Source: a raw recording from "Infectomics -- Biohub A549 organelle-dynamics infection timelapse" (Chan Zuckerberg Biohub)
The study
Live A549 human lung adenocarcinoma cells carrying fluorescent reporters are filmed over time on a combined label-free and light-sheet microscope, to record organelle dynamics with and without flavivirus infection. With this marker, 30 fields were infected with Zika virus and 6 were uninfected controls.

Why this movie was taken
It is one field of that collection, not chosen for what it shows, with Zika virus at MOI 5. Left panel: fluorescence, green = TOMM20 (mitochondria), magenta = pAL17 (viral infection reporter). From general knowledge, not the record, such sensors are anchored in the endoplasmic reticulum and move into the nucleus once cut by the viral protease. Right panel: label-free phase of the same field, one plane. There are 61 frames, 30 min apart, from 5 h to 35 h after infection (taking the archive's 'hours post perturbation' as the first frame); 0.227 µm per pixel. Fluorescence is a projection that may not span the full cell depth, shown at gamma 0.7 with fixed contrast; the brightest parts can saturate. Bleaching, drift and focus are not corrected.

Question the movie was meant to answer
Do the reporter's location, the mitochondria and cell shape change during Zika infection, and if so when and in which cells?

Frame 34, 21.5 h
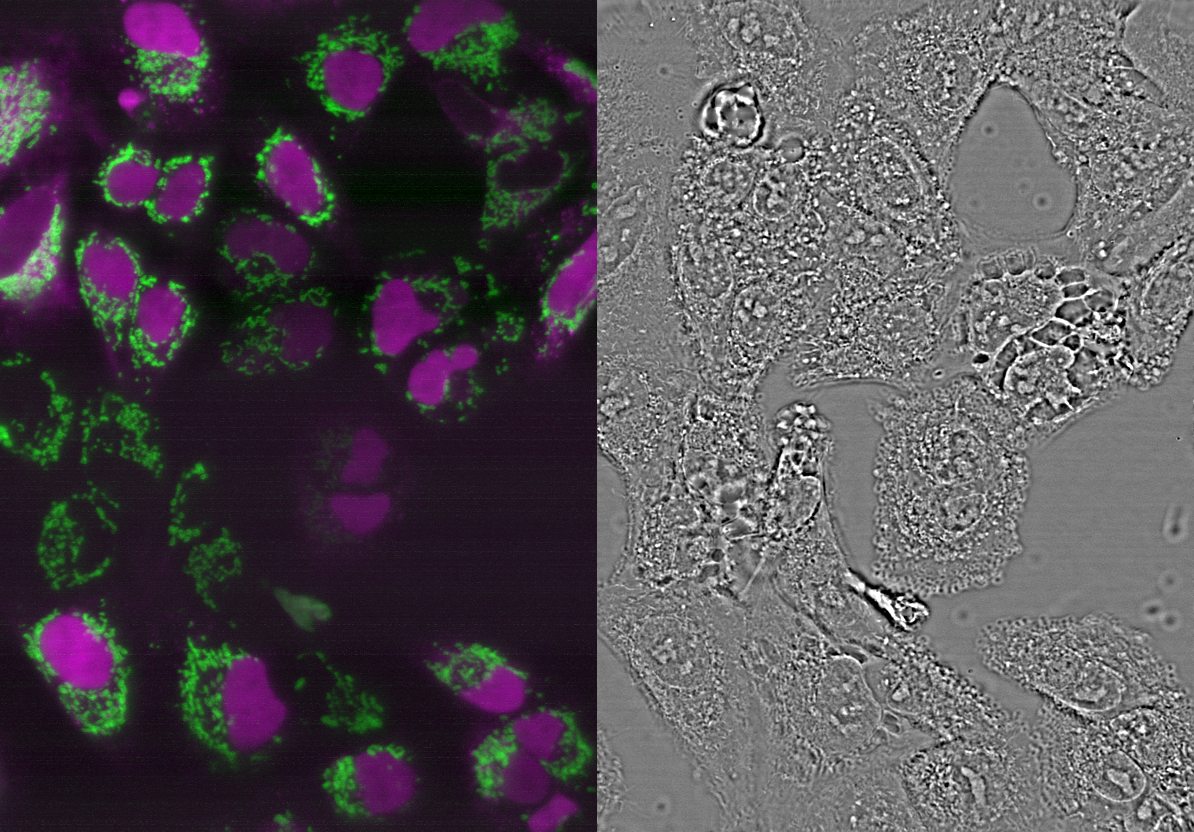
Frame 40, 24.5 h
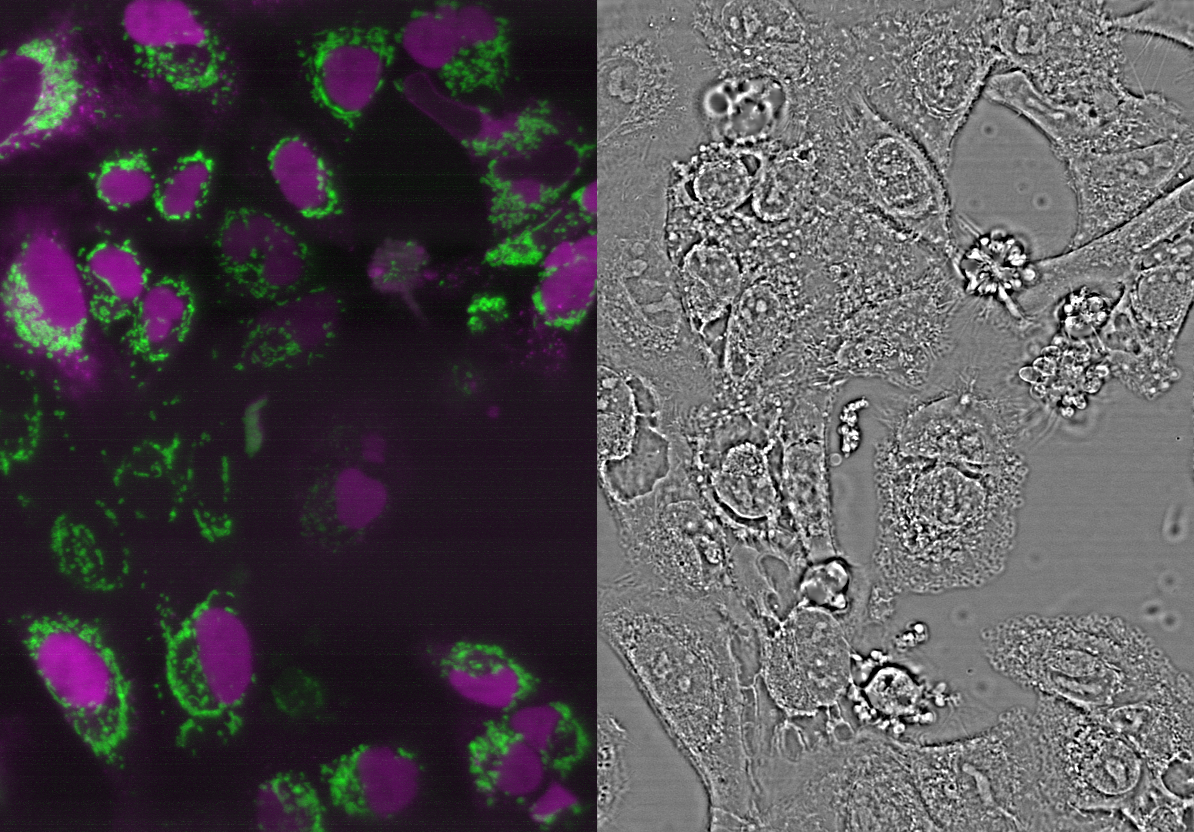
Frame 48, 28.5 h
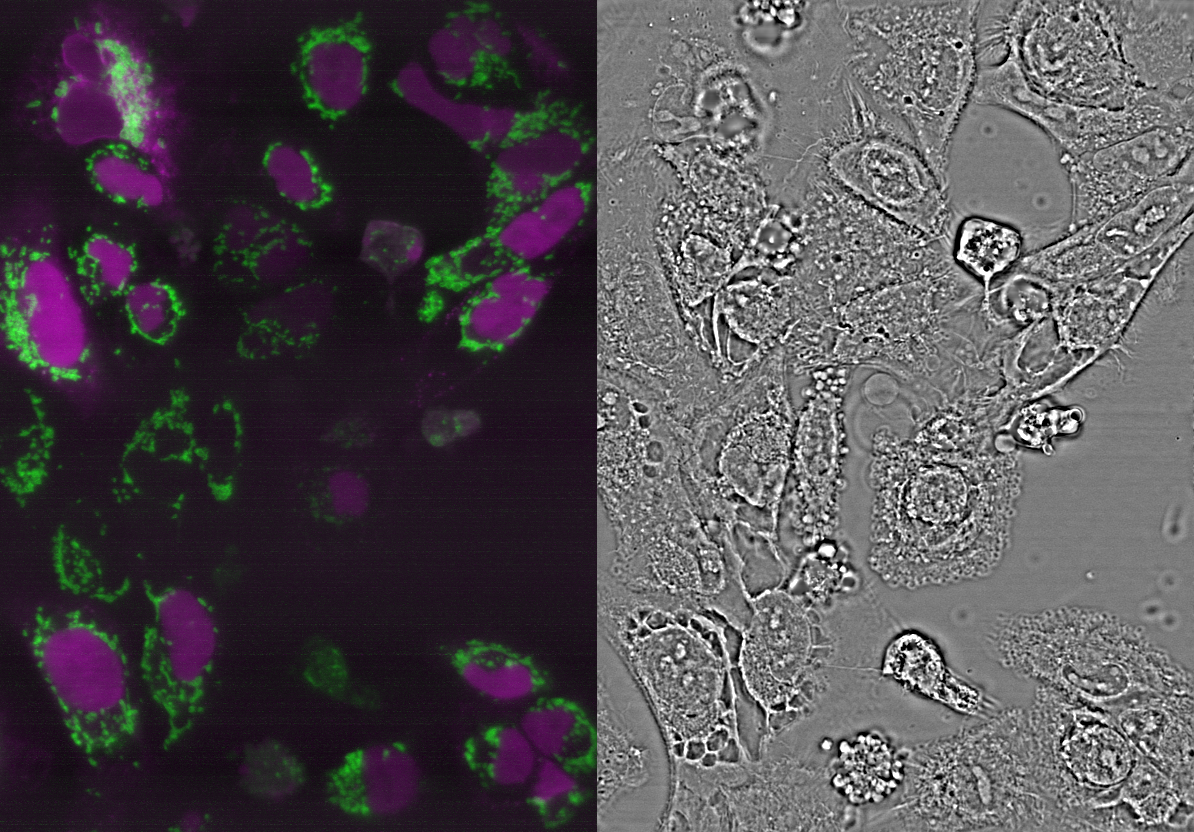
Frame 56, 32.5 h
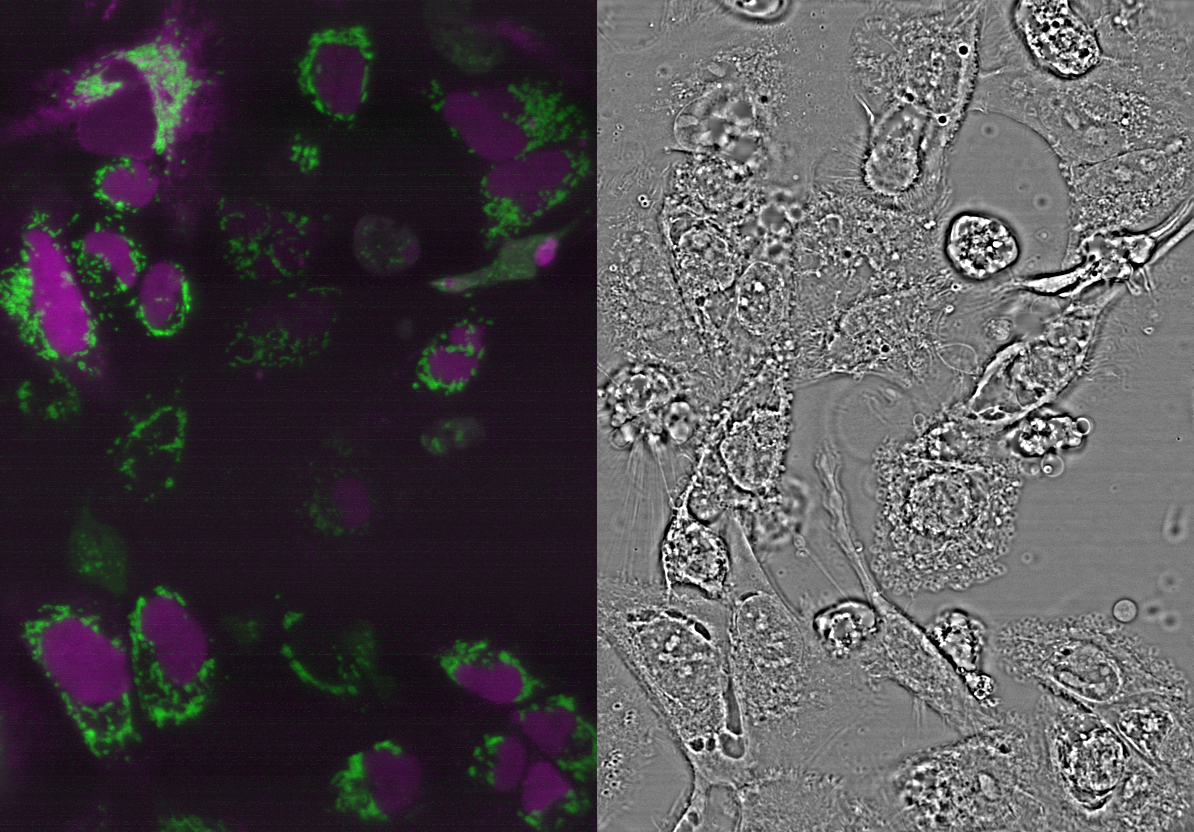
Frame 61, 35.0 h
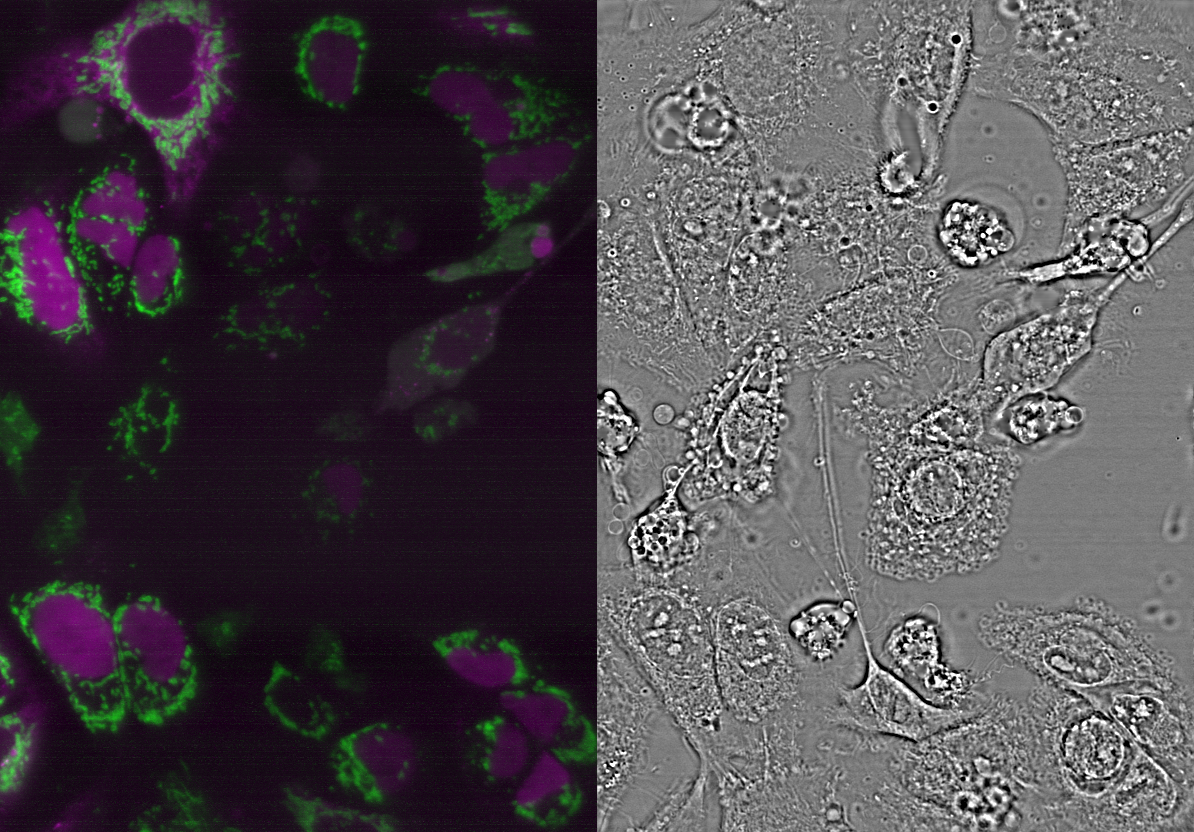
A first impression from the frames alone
A living interphase cell loses nuclear pAL17 abruptly and regains it, twice. Frames: at 25.5 h the nucleus is full. At 26.0 h it has dimmed sharply while reporter fills the cytoplasm and tail. It partly refills by 28.5 h, dips again around 30-31 h and is bright again by 32.5 h. The cell does not divide, stays attached and keeps distinct mitochondria. Known: soluble NLS cargo spills when the nuclear envelope ruptures and is re-imported after repair. Flavivirus protease has also been linked to nucleoporin cutting. Inference: repeated rupture and repair, or reversible loss of the nuclear transport barrier. Either would make this reporter's nuclear signal non-cumulative, so a single late time point could miss cells that had already shifted.

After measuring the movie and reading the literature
One cell's nucleus leaks and refills twice
In one cell of a Zika-infected culture that stayed attached and did not divide, a fluorescent protein held in the nucleus spilled into the cytoplasm within half an hour, was mostly gathered back over about three hours, then partly spilled and returned once more.

This is one cell with two events; it was not seen again in five other movies, and the tests that would settle its cause cannot be made on this file.

A nucleus that fills with a cleaved flavivirus reporter is usually read as a one-way mark of infection. In this cell it was not. Between 25.5 and 26.0 h its nuclear level fell from 407 to 123 and the cytoplasm, including the tail, lit up, with vacuoles standing out as dark holes. The reporter had moved: the whole-cell total kept 93% while tail signal rose from 7 to 79. A neighbour changed by 3%. Over three hours the nucleus refilled as the tail emptied with a half-life of about 1.1 h. At 29.5-30.5 h about half the nuclear signal was lost again, more slowly, with a smaller rise in the tail, and the nucleus refilled by 33.5 h.

Not everything is tidy. The whole-cell total slipped further after the first loss (1.41 at frame 44) and fell 22% through the second without recovering by frame 55, although the neighbour faded 19% then. Uncorrected, the nucleus regained 74% of its integrated signal after the first loss; it is complete only if the neighbour's fading is applied.

Phase images show one nucleus with nucleoli, no rounding and intact mitochondrial strands, so division and lysis are poor explanations. A lysing cell nearby looked quite different and did not recover. A projection that misses part of the cell could alter brightness or apparent nuclear area, but not fill the tail with reporter.

Envelope rupture and repair is the likeliest cause by inference. Ruptures in lamin-deficient cells show the same drop, repetition and roughly hour-long recovery (PMC4962089). Vacuoles gathered round the nucleus just before the first loss, but the neighbour was similarly surrounded and did not leak. No leak site or rupture marker is available, and a reversible failure of nuclear import would look much the same. Reported nucleoporin cleavage by the Zika protease (PMC7354628) would be expected to progress rather than reverse twice.

Whether the virus is responsible is untested. The screen was non-specific, with as many or more hits in controls, not all viewed, and control nuclei hold too little reporter to reveal a leak. Interphase rupture is well known; what is new is only the setting, a live cell in a flavivirus-infected culture, not found in print by a title-and-abstract search. The caution stands for this one cell: for some hours it looked less nuclear than before. Imaging every minute or two with an independent nuclear cargo and a rupture marker would separate rupture from import failure.

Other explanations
1) Reversible failure of nuclear import or the Ran gradient, or altered pores, with cleaved cargo leaking out through pores (about 30%). For: slow second loss, stressed vacuolated cell, reported nucleoporin cleavage by NS2B3 (PMC7354628). Against: near-complete first loss within 30 min and two recoveries are not expected of progressive proteolysis; a metabolic or ionic failure is not excluded.
2) Mitosis (<2%). Against: no rounding, one nucleus with nucleoli in every frame viewed.
3) Projection, focus, illumination, bleaching or display (<3% for the first loss, about 5% for the second). The projection may not span the cell, so a nucleus moving in depth could change nuclear brightness, area and totals, and the sustained area rise may be flattening. It would not fill the tail with reporter and outline vacuoles as dark holes in the same frame. No frames are averaged or spliced as far as I can see; no saturation at these frames; global black-level shifts at frames 29 and 59 do not coincide. The weaker conservation in the second event could partly be depth or fading.
4) Early lysis (about 3%). The lysing cell at the right edge shows diffuse green haze, fragmented mitochondria and no recovery; the target keeps sharp TOMM20 and recovers.
5) New cleavage and import adding to refilling: possible in part; the raw data cannot separate it from re-import of the spilled pool, though the tail empties as the nucleus fills.

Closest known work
Nearest opened: PMC4962089 (passages). Lamin A/C-deficient cells with NLS reporters show repetitive interphase ruptures with sudden drop and recovery. Same: drop, recovery, repetition, time scale. Differs: lamin knockout, no virus, independent nuclear reference marker. What is left as new is only the setting: one cell in a flavivirus-infected culture, seen through a protease reporter.
PMC7354628 (passages): ZIKV and DENV alter the nuclear envelope (TEM) and nucleoporins via NS2B3 in Huh-7 cells. Differs: fixed cells and blots; no live, reversible event in the passages read.
PMC9640912 (passages): ER-anchored NLS reporter cleaved by flavivirus protease; in U2OS with DENV over 20 h the nuclear signal keeps rising. Differs: no loss and regain in the passages read, shorter filming, other virus.
PMC12336820 (passages): same reporter family, nuclear signal rises steadily; no reversal in the passages read.
Not opened, abstracts only: PMC13761373 (blebs lead to multiple ruptures), PMC8657813 (transient interphase rupture and ESCRT repair), PMC9555206 (ZIKV vacuoles as a paraptosis signature).

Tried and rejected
Automated screens for nuclear drop with cytoplasmic rise in main plus five movies. A check found the first loss and missed the second. A check's calm-phase filter removed the target itself, so it does not count as a negative. A check found both losses but is non-specific (8 hits in main, 10, 13, 24 in infected fields, 31 and 28 in controls; only the first 40 drawn), so event rates cannot be compared and no enrichment in infected fields is claimed. A well A4 cell (frames 52-55, lower left) kept a bright nucleus while its cytoplasm brightened and then died with blebs. The right-edge cell of the main movie is lysis. Later A4, B3 and B4 candidates drawn were death, movement, neighbours crossing or unchanged nuclei. The whole-cell ROI is unusable after about frame 55 because the neighbour enters it, so conservation through the second recovery was not measured.

